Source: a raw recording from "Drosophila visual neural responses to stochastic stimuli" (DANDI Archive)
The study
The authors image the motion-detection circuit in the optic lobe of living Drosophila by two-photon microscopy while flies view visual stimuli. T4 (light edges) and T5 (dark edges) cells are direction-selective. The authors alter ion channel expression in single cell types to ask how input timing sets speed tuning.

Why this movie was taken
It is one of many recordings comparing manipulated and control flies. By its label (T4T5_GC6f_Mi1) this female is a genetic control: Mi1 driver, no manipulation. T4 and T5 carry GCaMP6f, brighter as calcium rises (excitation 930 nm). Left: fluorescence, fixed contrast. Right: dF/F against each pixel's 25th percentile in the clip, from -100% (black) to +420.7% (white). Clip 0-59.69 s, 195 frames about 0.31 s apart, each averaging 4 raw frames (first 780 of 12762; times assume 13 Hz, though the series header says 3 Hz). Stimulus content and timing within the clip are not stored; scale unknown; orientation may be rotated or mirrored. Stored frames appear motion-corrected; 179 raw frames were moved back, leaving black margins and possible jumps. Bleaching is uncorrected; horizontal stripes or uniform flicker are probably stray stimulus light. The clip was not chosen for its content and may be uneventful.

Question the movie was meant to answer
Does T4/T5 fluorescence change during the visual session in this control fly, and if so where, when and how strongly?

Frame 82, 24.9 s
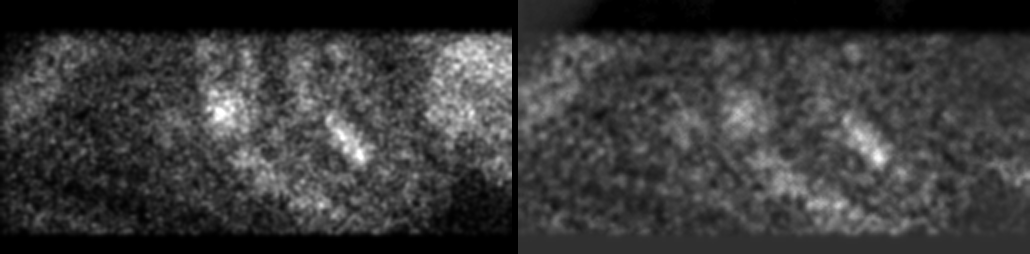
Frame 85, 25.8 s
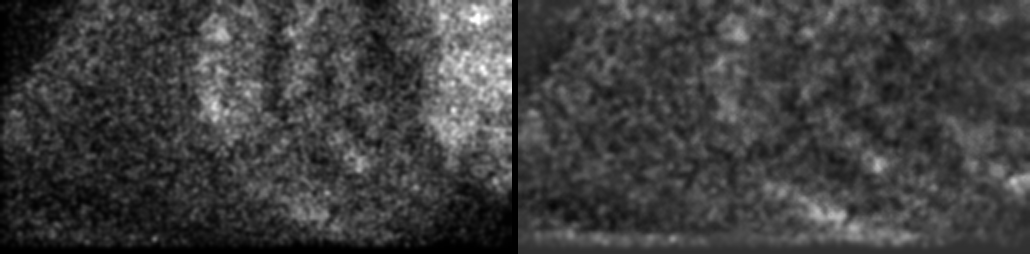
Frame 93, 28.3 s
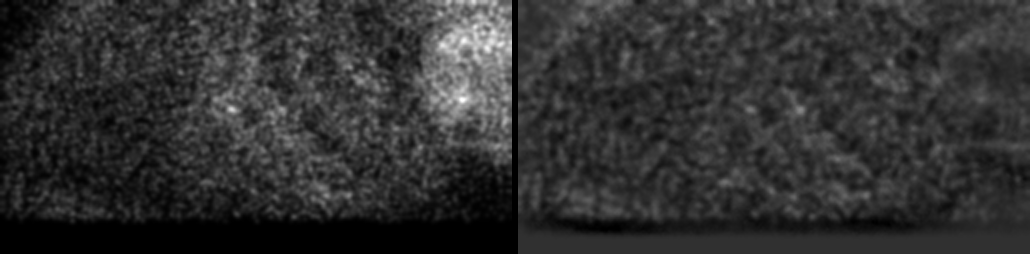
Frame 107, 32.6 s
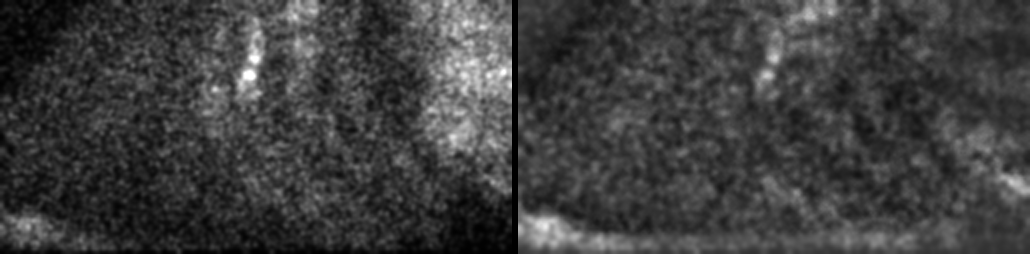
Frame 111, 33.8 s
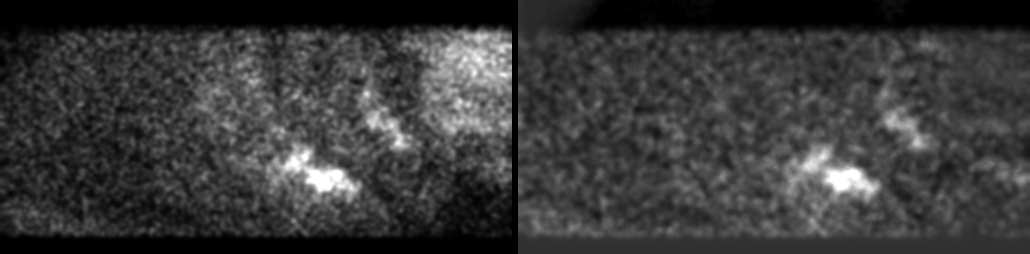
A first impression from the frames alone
Neuropil outside the four bands brightens in both falling-light waves, so it could be T5 dendrites in the lobula. Frames: a diffuse oblique patch brightens at the far edge, in fluorescence and dF/F, at 24.9 to 25.5 s and again at 45.8 s. Both times fall a little over 1 s into a wave with falling stray light. The two waves travel in opposite directions. The sampled frames of the rising-light waves (12.3 to 13.5 s, 33.8 s) show no comparable patch. The notes put it down to movement. Knowledge: T5 dendrites lie in the lobula, next to lobula plate layer 1, and respond to dark edges. T4/T5 cell bodies lie on the layer 4 side. Inference: if the dense tissue, which breaks into rounded blobs and stays near baseline, is cell bodies, then the outermost band is layer 1 and the far edge faces the lobula. A patch seen only with dark edges would then be a T5 dendritic signal, separating T5 from T4 by anatomy in one recording. Weakness: the same edge is weakly raised near 4.9 to 7.7 s and 52 s without a wave, so tissue moving in is a serious alternative.

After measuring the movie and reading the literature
Dark edges light up a probable T5 dendrite band
In one fly's optic lobe, a strip beyond the four motion-output layers lit up as a travelling wave in both of two dimming events and in neither of two brightening events, which fits the input branches of the dark-edge motion cells and is not explained by measured tissue movement.

What is lacking comes first: no lobula marker, no T5-only recording, no stimulus log, and no repeat. Of five other flies, one has the same layout, and its corresponding strip shows no wave in any of four events. That fly's falling-light responses were weak, so the test is weak, but it did not help.

What is seen is clear. In one fly, a band along the upper-left tissue boundary brightened in 2 of 2 falling-light events and 0 of 2 rising-light events. Its six brightest frames of 195 are 80-82 and 149-151. It is not a static patch: the bright spot runs up the band in the first event and down it in the second, in step with the waves in the four lobula plate bands. Position and peak time correlate at -0.97 and 0.97, against at most 0.77 in quiet windows; the rising-light events give -0.27 and 0.06. The frames before my registration give the same order. A strip just inside shows nothing.

Movement was the serious alternative, because this recording moves a lot. Displacement and focus proxies explain about 0.6 of the band's ordinary variance, yet both falling-light events stand above 7 SD once these are removed, and both rising-light events stay below 1.5. The first rising-light event has a similar black margin and no patch. Averaging, blanking and excerpting cannot make an ordered run, though the excerpt restricts us to one repeat of each event.

The cause is inferred. T5 cells take dark-edge input on dendrites in the posterior lobula; T4 cells take light-edge input in the last medulla layer. A layer of mixed T5 dendrites should answer dark edges in both directions, while output layers divide the directions, and that is the pattern here. A lower-left band flashes in one rising-light event and weakly in the other, as T4 dendrites might, but that band also wanders with movement. In a toxin fly an outer band answers only rising light, but so does its whole lobula plate; in another control fly an outer band answers all four events. Outer bands are thus not uniformly informative.

The source paper could not be opened; its abstract does not mention this. The nearest opened paper already imaged T5 dendrites in the lobula and mapped their OFF receptive fields. What remains is an incidental one-fly view of a known response, and a practical hint: in mixed T4/T5 recordings, look beyond the four layers, where dendritic place may separate the two cell types.

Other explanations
1. Tissue or focus movement (0.04). FOR: 179 shifted raw frames; margins coincide with parts of A, B, C and D; displacement and focus proxies do explain about 0.6 of the band's ordinary variance. AGAINST: B and D stay above 7 SD after both regressions; A has a like margin and no patch; the patch runs along the band both ways in unregistered frames too.
2. Stray stimulus light (under 0.01). AGAINST: light falls while the band brightens locally.
3. T4 dendrites in medulla, with polarity misread (0.05). FOR: polarity is inferred from stray light. AGAINST: position opposite the dense tissue, order parallel to the lobula plate, and the lower-left band's opposite preference.
4. T4/T5 fibres of the inner chiasm, other neuropil or leaky expression (0.05). FOR: no marker, and the same-layout fly shows no wave. AGAINST: sharp outer-boundary band; the inner strip, where fibres would run, shows no wave.

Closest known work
NEAREST: PMC8371135 (opened). Recorded GCaMP6f in T5 dendrites in the lobula with Tm9 terminals and mapped OFF receptive fields. Same proposed compartment and polarity; differs in T5-targeted expression, bars and single ROIs. Left as new: only an incidental view, in one fly, of such a wave next to the lobula plate in a mixed T4/T5 line.
PMC7069908 (opened): review of Maisak et al. 2013; ON-T4, OFF-T5, dendrite places, one direction per layer. Explains the pattern.
PMC5582866 (opened): T4/T5 tuning with ROIs in the lobula plate, not dendrites.
PMC6797552 (opened): second chiasm anatomy, Lo1 contacts, medulla-lobula inversion. Anatomy only.
PMC13211874 (opened): separates T4 from T5 terminals by ON/OFF edge response, not by dendritic place.
PMC5047565 (opened): retinotopic terminal maps in the lobula plate, gratings only.

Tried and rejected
AGAINST THE READING, all of it: no wave in the one same-layout fly, 0 of 4 events; 0 of 5 other movies repeat it; band mean only 3.6-4.7 SD before regression; displacement proxies explain about 0.6 of ordinary variance; the left band of rec_15982699 responds in all four events (13, 8, 17, 6 SD), so outer bands are not always polarity-selective, though its identity is unknown; the lower-left band of the main movie also rises to 0.7-0.9 near frames 27-33, 60-66 and 120-127, and its ROI mean is 0.40 at frame 146 in D, and in a check one quiet window reaches Z 5.0 and the fitted velocity in A had the sign opposite to the later peak order, so no travel is claimed there.
REJECTED: the weak rise near 52 s (absent); displacement and focus as full causes.
PROCESSING: the fluorescence panel, not dF/F, was measured, so the 25th-percentile baseline in dF/F cannot create it. Averaging 4 raw frames blurs over 0.31 s but cannot make an ordered run over about 5 stored frames. Moving frames back and blanking leaves black or dimmed rows, not a bright run, and the order is the same in frames I did not register further. The 60 s excerpt does limit it to one repeat each. The true frame interval is uncertain (13 or 3 Hz header).

